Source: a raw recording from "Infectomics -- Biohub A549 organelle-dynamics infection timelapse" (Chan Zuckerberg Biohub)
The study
A collection of 3D timelapses of live A549 human lung adenocarcinoma cells carrying fluorescent reporters, filmed on Mantis, a combined label-free and light-sheet microscope, to follow organelles with and without flavivirus infection. With this marker, 9 uninfected fields (well A2) and 45 dengue virus fields (MOI 5, five other wells) were filmed.

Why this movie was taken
It is one of the uninfected control fields, with no virus or vehicle added, for comparison with the dengue wells. Left: fluorescence, green = TOMM20 (mitochondria), magenta = pAL40 (viral infection reporter). From general knowledge, not the record, such flavivirus sensors are anchored in the endoplasmic reticulum and move into the nucleus once cut by the viral protease. Right: label-free phase of the same field, one plane. 67 frames, 30 min apart, from 4 h to 37 h after the other wells were infected (taking the archive's time as the first frame); 0.227 µm per pixel. Fluorescence is a projection that may not span the full cell depth, shown at gamma 0.7 with fixed contrast; bright parts can saturate. Bleaching, drift and focus are uncorrected. Fields of one well may overlap. The field was not chosen for any event.

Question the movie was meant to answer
Without virus, how do the mitochondria, the reporter's brightness and location, and the cells' shape, number and behaviour compare over these 33 h?

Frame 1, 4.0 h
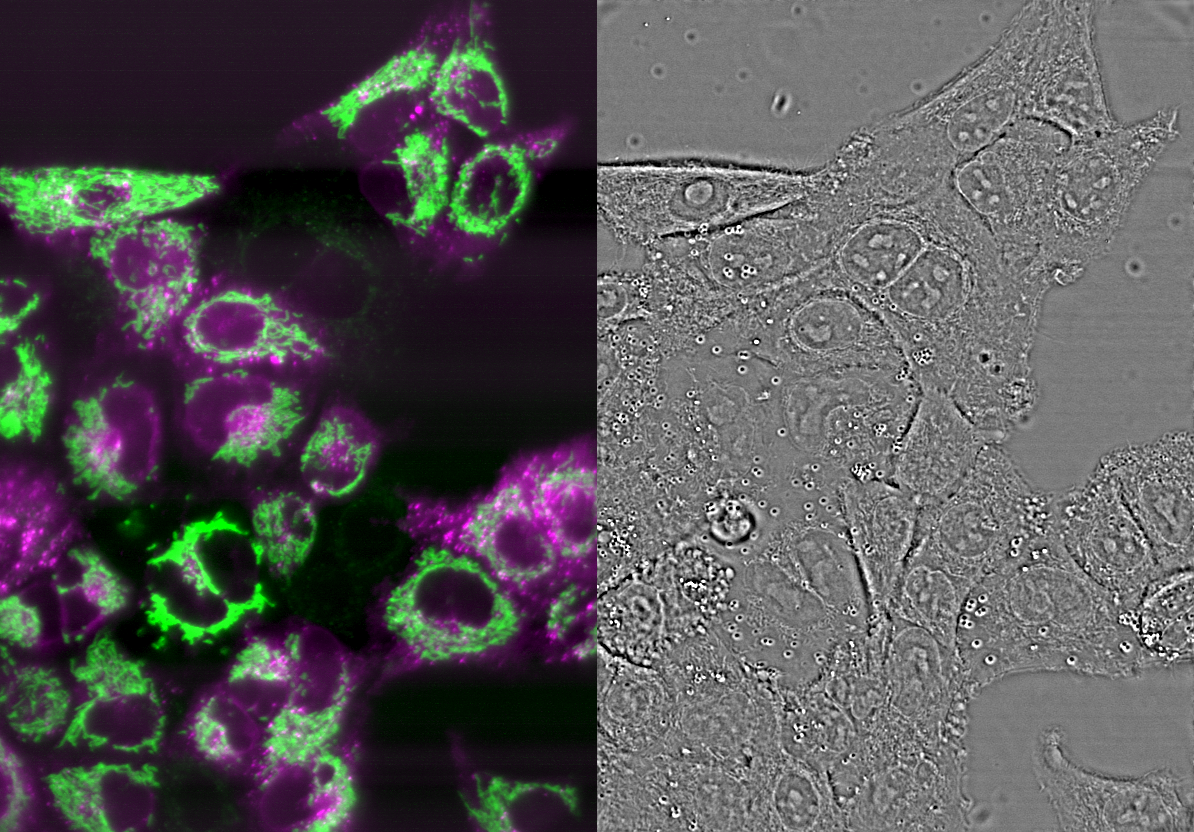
A549 cells, an epithelial-like lung cancer line, form a spread patch with open margins here, so they have room to migrate and divide. TOMM20, a receptor of the outer-membrane protein import machinery, outlines their mitochondria, which fuse, divide and move along microtubules. The pAL40 reporter should stay outside the nucleus unless viral protease cuts it. This uninfected field therefore tests how much the mitochondria, reporter and cells change through growth, crowding and imaging alone.

At 4 h most cells look healthy: they are flat, with clear nuclei and nucleoli, and none is plainly in mitosis. Their mitochondria form filamentous networks around the nucleus, often heaped on one side. The reporter concentrates beside many nuclei, outlines some, and forms cytoplasmic puncta in others, probably endomembrane compartments. Some nuclei are dark but others carry a diffuse haze; ER above and below the nucleus could add to this in projection, so haze alone cannot mean cleavage.

Expression varies widely. Two adjoining nuclei near the upper patch have almost no label, whereas one cell with two nuclear spaces has intense TOMM20 in thick, clumped mitochondria and little reporter, perhaps from TOMM20 overexpression. One granule-filled cell and a small refractile body suggest some background stress or death without virus.

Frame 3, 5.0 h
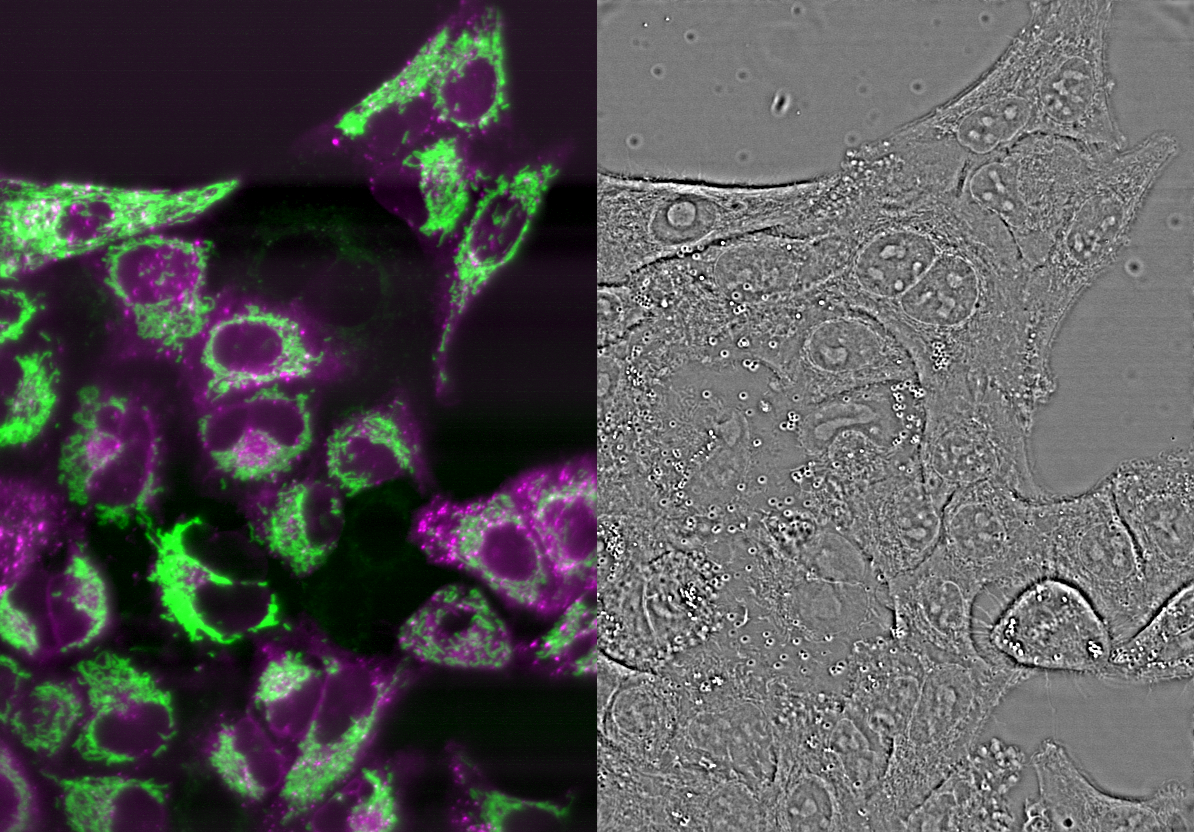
One cell at the right-hand margin has pulled in from its substrate and is probably rounding for mitosis. It was still broad and flat at 4.5 h, but by 5 h it is compact with a bright phase edge and fine retraction fibres. Its mitochondria no longer ring a large clear nucleus; they fill the cell around a small, irregular dark centre, as expected if chromosomes are condensing. No spindle or metaphase plate is visible, so detachment remains possible.

The intensely TOMM20-labelled cell makes contact with its upper-left neighbour, which has one nucleus, compact reporter beside it and TOMM20 at most about half as bright. At 4 and 4.5 h a gap free of reporter and mitochondria separates them; by 5 h thin mitochondria bridge it from the neighbour to the clumped mass. They may be joining, or one cell may simply be sliding over the other.

On the right side of the upper group, a cell that was oval at 4 h has stretched into a thin form and drawn its mitochondria into a long tail, probably along microtubules. The spindle-shaped cell at the upper free edge was already stretched at 4 h.

The reporter stays largely beside and around nuclei, with no clear nuclear gain, so these shape changes alone do not mimic cleavage.

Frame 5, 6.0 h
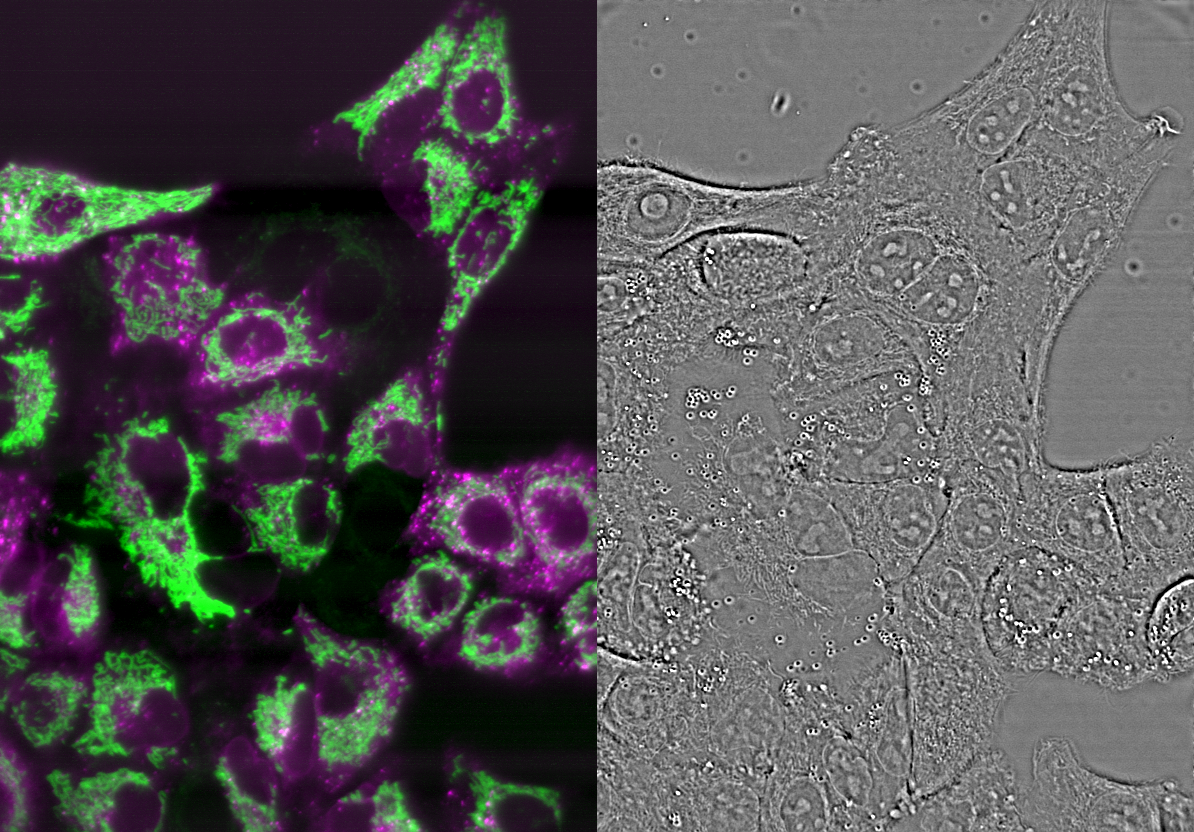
The intensely TOMM20-labelled binucleate cell appears to fuse with its single-nucleus neighbour. By 5.5 h mitochondria and reporter puncta run unbroken between the two, and the neighbour's compact reporter mass is scattering. By 6 h brightly labelled mitochondria run up both sides of the neighbour's nucleus, while the clumped mass loosens into filaments, as if spreading through a larger shared cytoplasm. Without a membrane marker overlap is not fully excluded, but overlap alone should not scatter the neighbour's reporter.

The rounded cell at the right-hand margin was in mitosis, which settles the earlier doubt about detachment. By 5.5 h it has split into two small, rounded daughters, each with its own mitochondria, and by 6 h both have flattened and regained mitochondria-ringed nuclei. Both inherit mitochondria and reporter, and their nuclei stay dark. That fits an ER-anchored reporter excluded as the nuclear envelope re-forms: without protease, division has not moved it into the nucleus.

A second cell, beneath the spindle-shaped one at the free edge, has just rounded. Its clear nuclear outline has gone, and mitochondria and reporter now spread across its centre, probably marking mitotic entry. This central reporter signal could be mistaken for nuclear gain.

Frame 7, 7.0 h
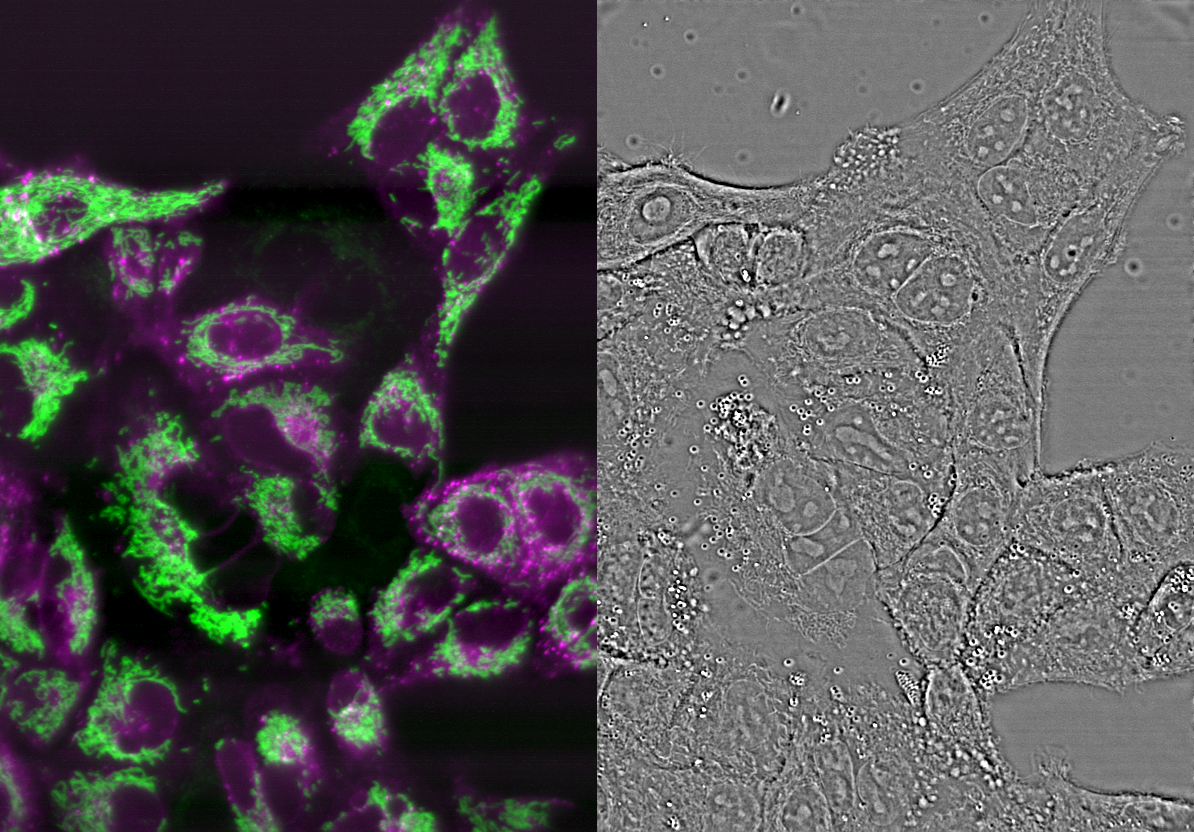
The second rounded cell has now completed division, confirming mitotic entry. It rounds into a small, dense ball by 6.5 h and by 7 h is two small daughters pressed together, each with mitochondria and reporter. The reporter signal across its centre has resolved into two cells, so it was not nuclear gain.

A third cell, in the lower middle of the patch, probably divides too. At 6 h it is broad and flat. By 6.5 h it has lost that spread form, and a vigorously blebbing cell stands at its upper end. At 7 h two compact cells lie there, their mitochondria capping opposite outer ends. A tall, rounded cell may leave the projected depth, which could explain its faint 6.5 h signal. Blebbing fits strong cortical contraction during division, so need not mean death.

The intensely TOMM20-labelled cell and its former neighbour now behave as one. By 7 h their mitochondria form a single column beside three nuclei in a row, matching two plus one, and the neighbour is no longer found as a separate cell. Reporter seams between the nuclei coincide with sharp phase lines, probably ER in thin cytoplasm. TOMM20 is still about twice as bright at the old cell's end, so the contents have not yet mixed. Nuclei remain mostly reporter-poor.

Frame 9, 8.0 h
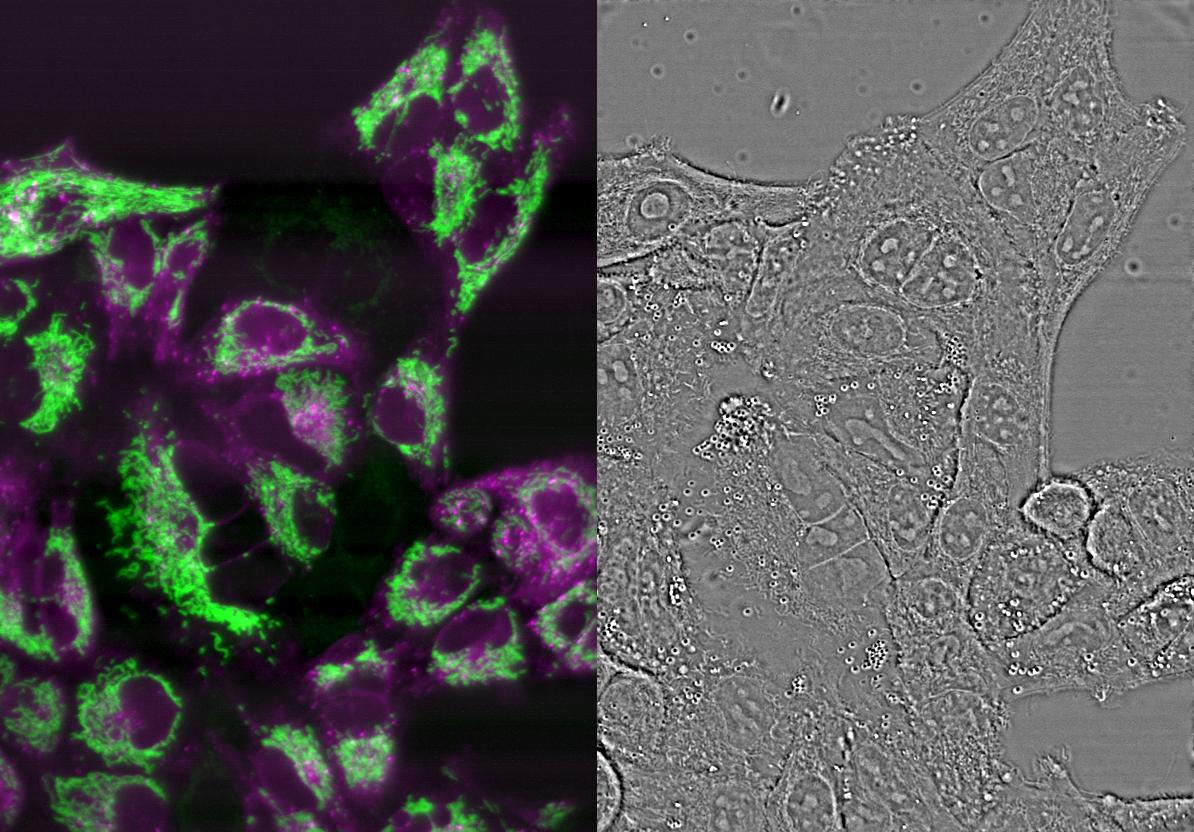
A fourth cell divides, in the strongly reporter-labelled pair at the right-hand margin. At 7 h its mitochondria ring a clear nucleus. By 7.5 h it has drawn in, with mitochondria and reporter around a small dark centre, and by 8 h it is two bright-edged, compact daughters. Actin-driven rounding and cytokinesis probably drive this change. The reporter spread through each daughter is not good evidence of nuclear entry until their nuclei can be resolved.

The third division now looks secure: both lower-middle daughters spread while their mitochondria still cap opposite outer ends. The second pair also flattens and regains reporter-poor nuclei outlined by mitochondria, showing recovery within about an hour.

The fused, intensely TOMM20-labelled cell keeps a filamentous column beside its three nuclei. The lower reporter seam coincides with a sharp phase boundary and carries a few TOMM20 spots, as expected for thin cytoplasm squeezed between closely packed nuclei. TOMM20 remains about 1.7 times as bright at one end of the column, so mitochondria from the two parent cells are still only partly mixed.

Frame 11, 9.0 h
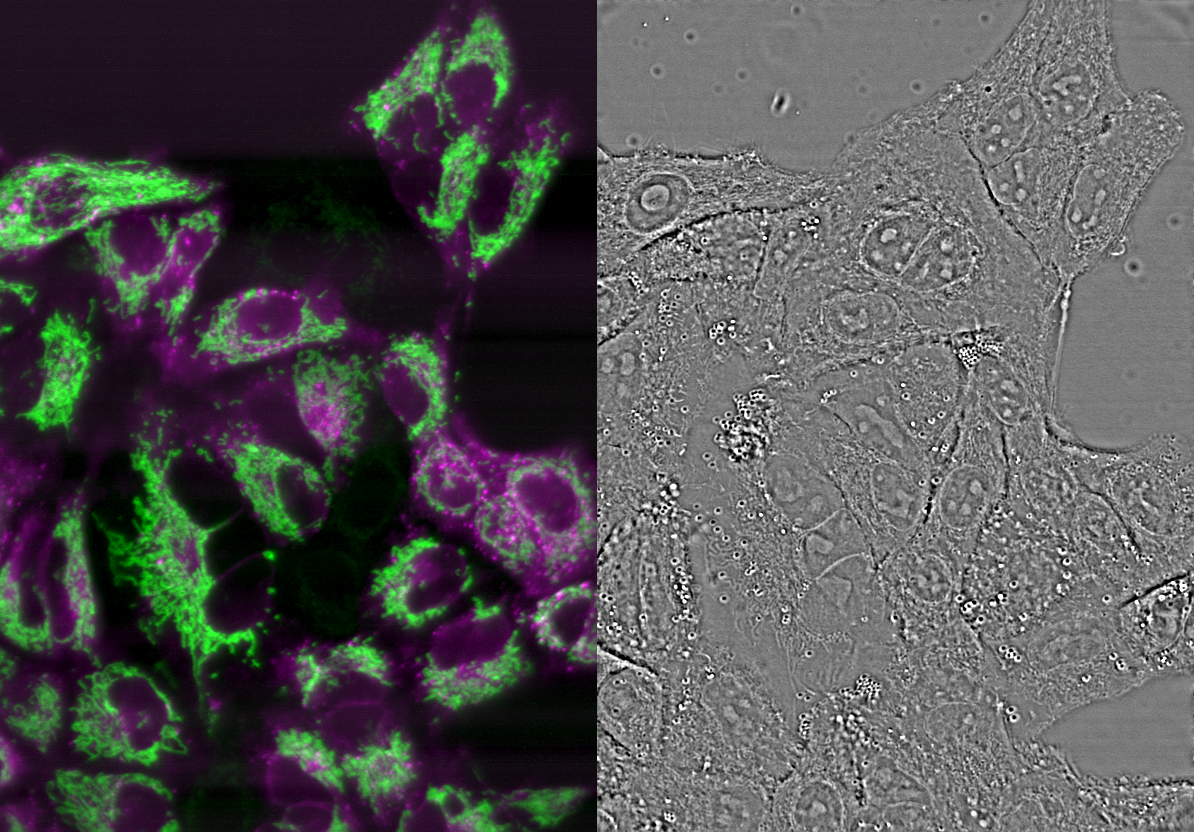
The fourth division ends with recovery: by 8.5 h both daughters at the right-hand margin have flattened against their neighbours, and by 9 h they have resolved nuclei with nucleoli. Reporter and mitochondria gather around each nucleus, though some signal still crosses it, probably from cytoplasm above or below. As in the earlier divisions, the daughters re-spread within an hour, without convincing evidence of nuclear reporter gain.

The cell on the right side of the upper group is shifting its body. By 9 h it has spread a broad front into free space, while its mitochondria have withdrawn from the opposite tail, now a thin, bright strand. Actin-driven protrusion with rear contraction probably explains this.

The fused, intensely TOMM20-labelled cell now extends mitochondria into a seam between its nuclei, and TOMM20 spots dot the lowest nucleus's far rim, so its mitochondria are beginning to reach around all three nuclei through shared cytoplasm. They stay filamentous, so the mass is rearranging rather than fragmenting.

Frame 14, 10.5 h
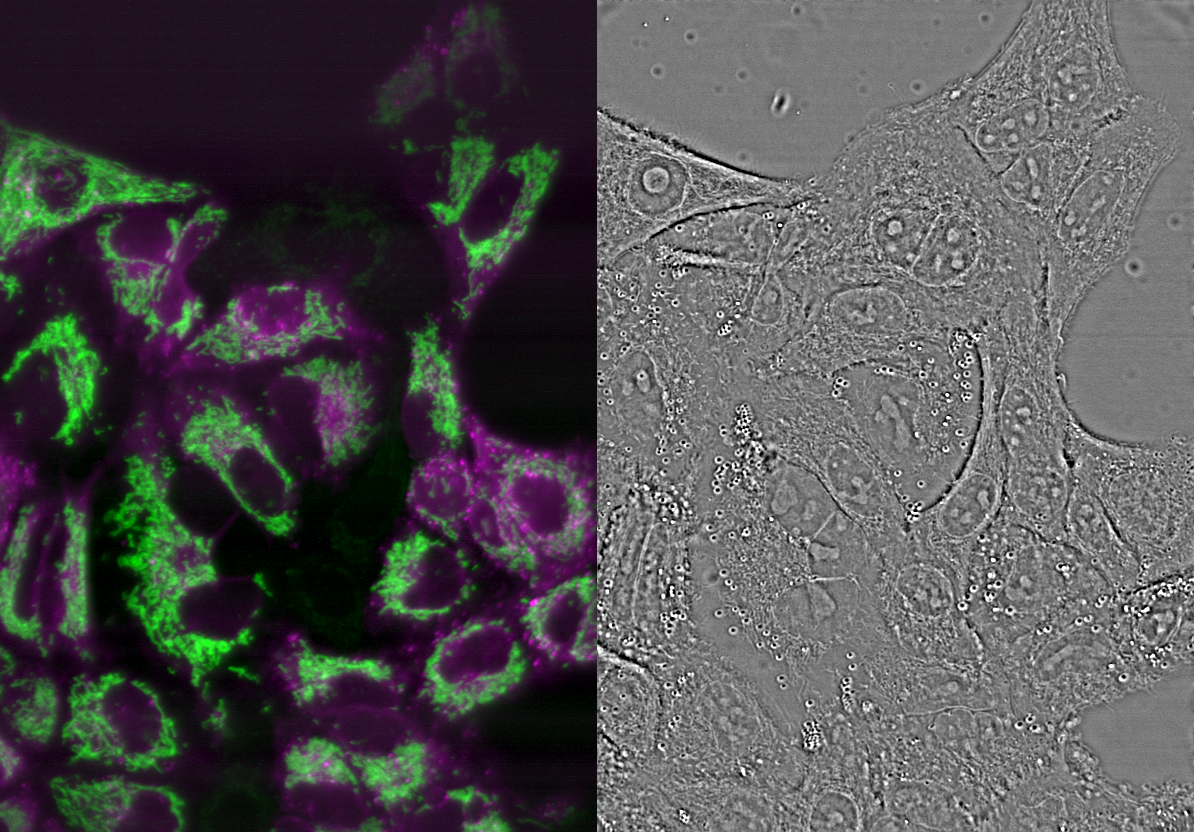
The patch is migrating and remodelling without a new clear division. At the upper free edge, the spindle-shaped cell fans out into a triangle with taut edges, probably under actomyosin tension, and its mitochondria spread with it but still taper toward the tip. The thin tail of the cell on the right of the upper group is gone by 9.5 h; by 10.5 h a broader sheet fills that margin, suggesting renewed protrusion.

In the middle, a granule-rich cell builds a curved, sharp edge against its neighbour, which narrows with its mitochondria drawn into a column. Granule clusters loosen, some lining that edge, perhaps through motor transport. Near the lower margin, a cell's one-sided mitochondria now encircle its nucleus.

The two uppermost cells lose both markers abruptly at 10.5 h yet look intact in phase, so uneven illumination or depth capture is likelier than mitochondrial loss. Elsewhere, nuclei show no sustained reporter gain.

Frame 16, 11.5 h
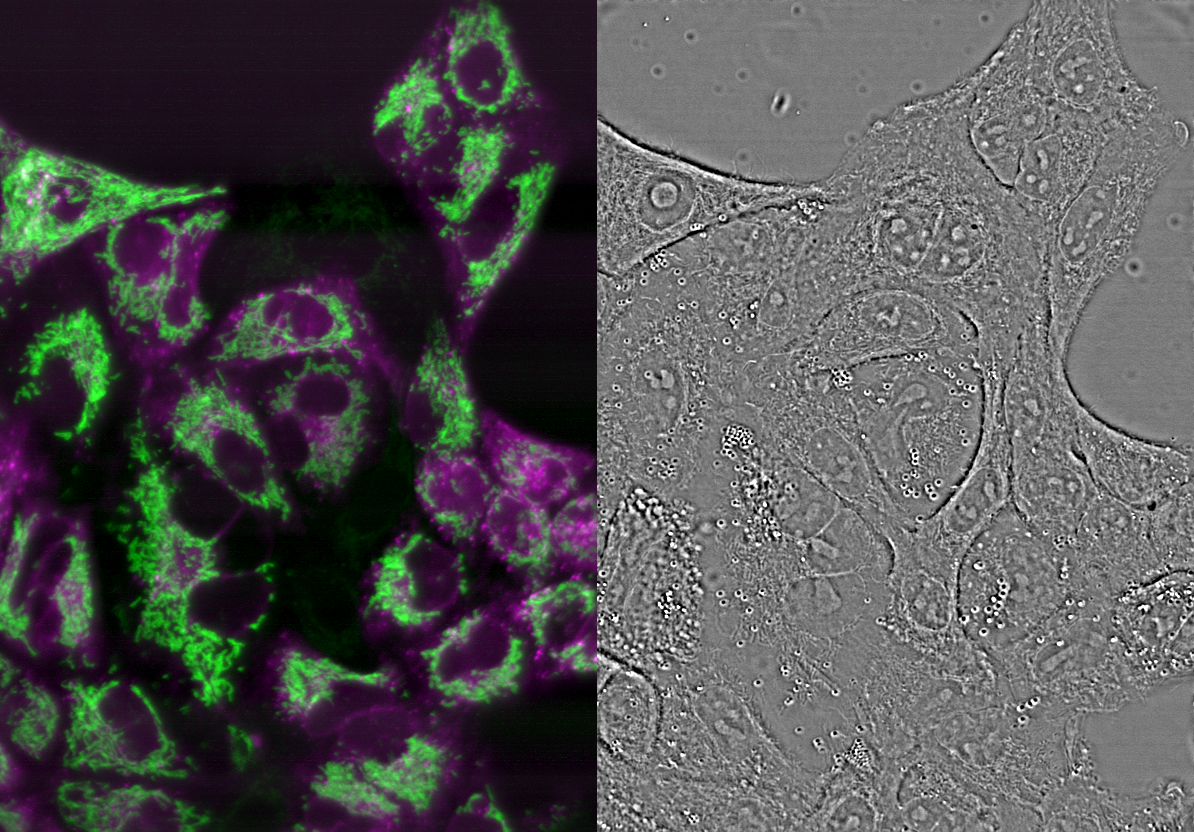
A fifth cell, probably the undivided partner in the strongly reporter-labelled pair at the right-hand margin, goes through mitosis. At 10.5 h mitochondria and reporter ring its large nucleus; by 11 h it has rounded, with a bright phase edge and a small, irregular dark centre where condensed chromosomes probably exclude both labels. By 11.5 h the ball is gone and two smaller, flattening cells lie there, probably its daughters. Their reporter is bright but not clearly nuclear, as after earlier divisions.

In the central granule-rich cell, mitochondria reach from one side to encircle a rounded dark space within an hour, leaving a second space beside them. The nucleus may be lobed or turning, or the cell may have two; motor transport along microtubules probably carries the mitochondria. In the cell above, filaments now cross over the nucleus, showing that label from outside it can overlap it in projection.

The two uppermost cells regain both markers by 11 h with filamentous mitochondria, confirming that their dimming was an imaging effect.

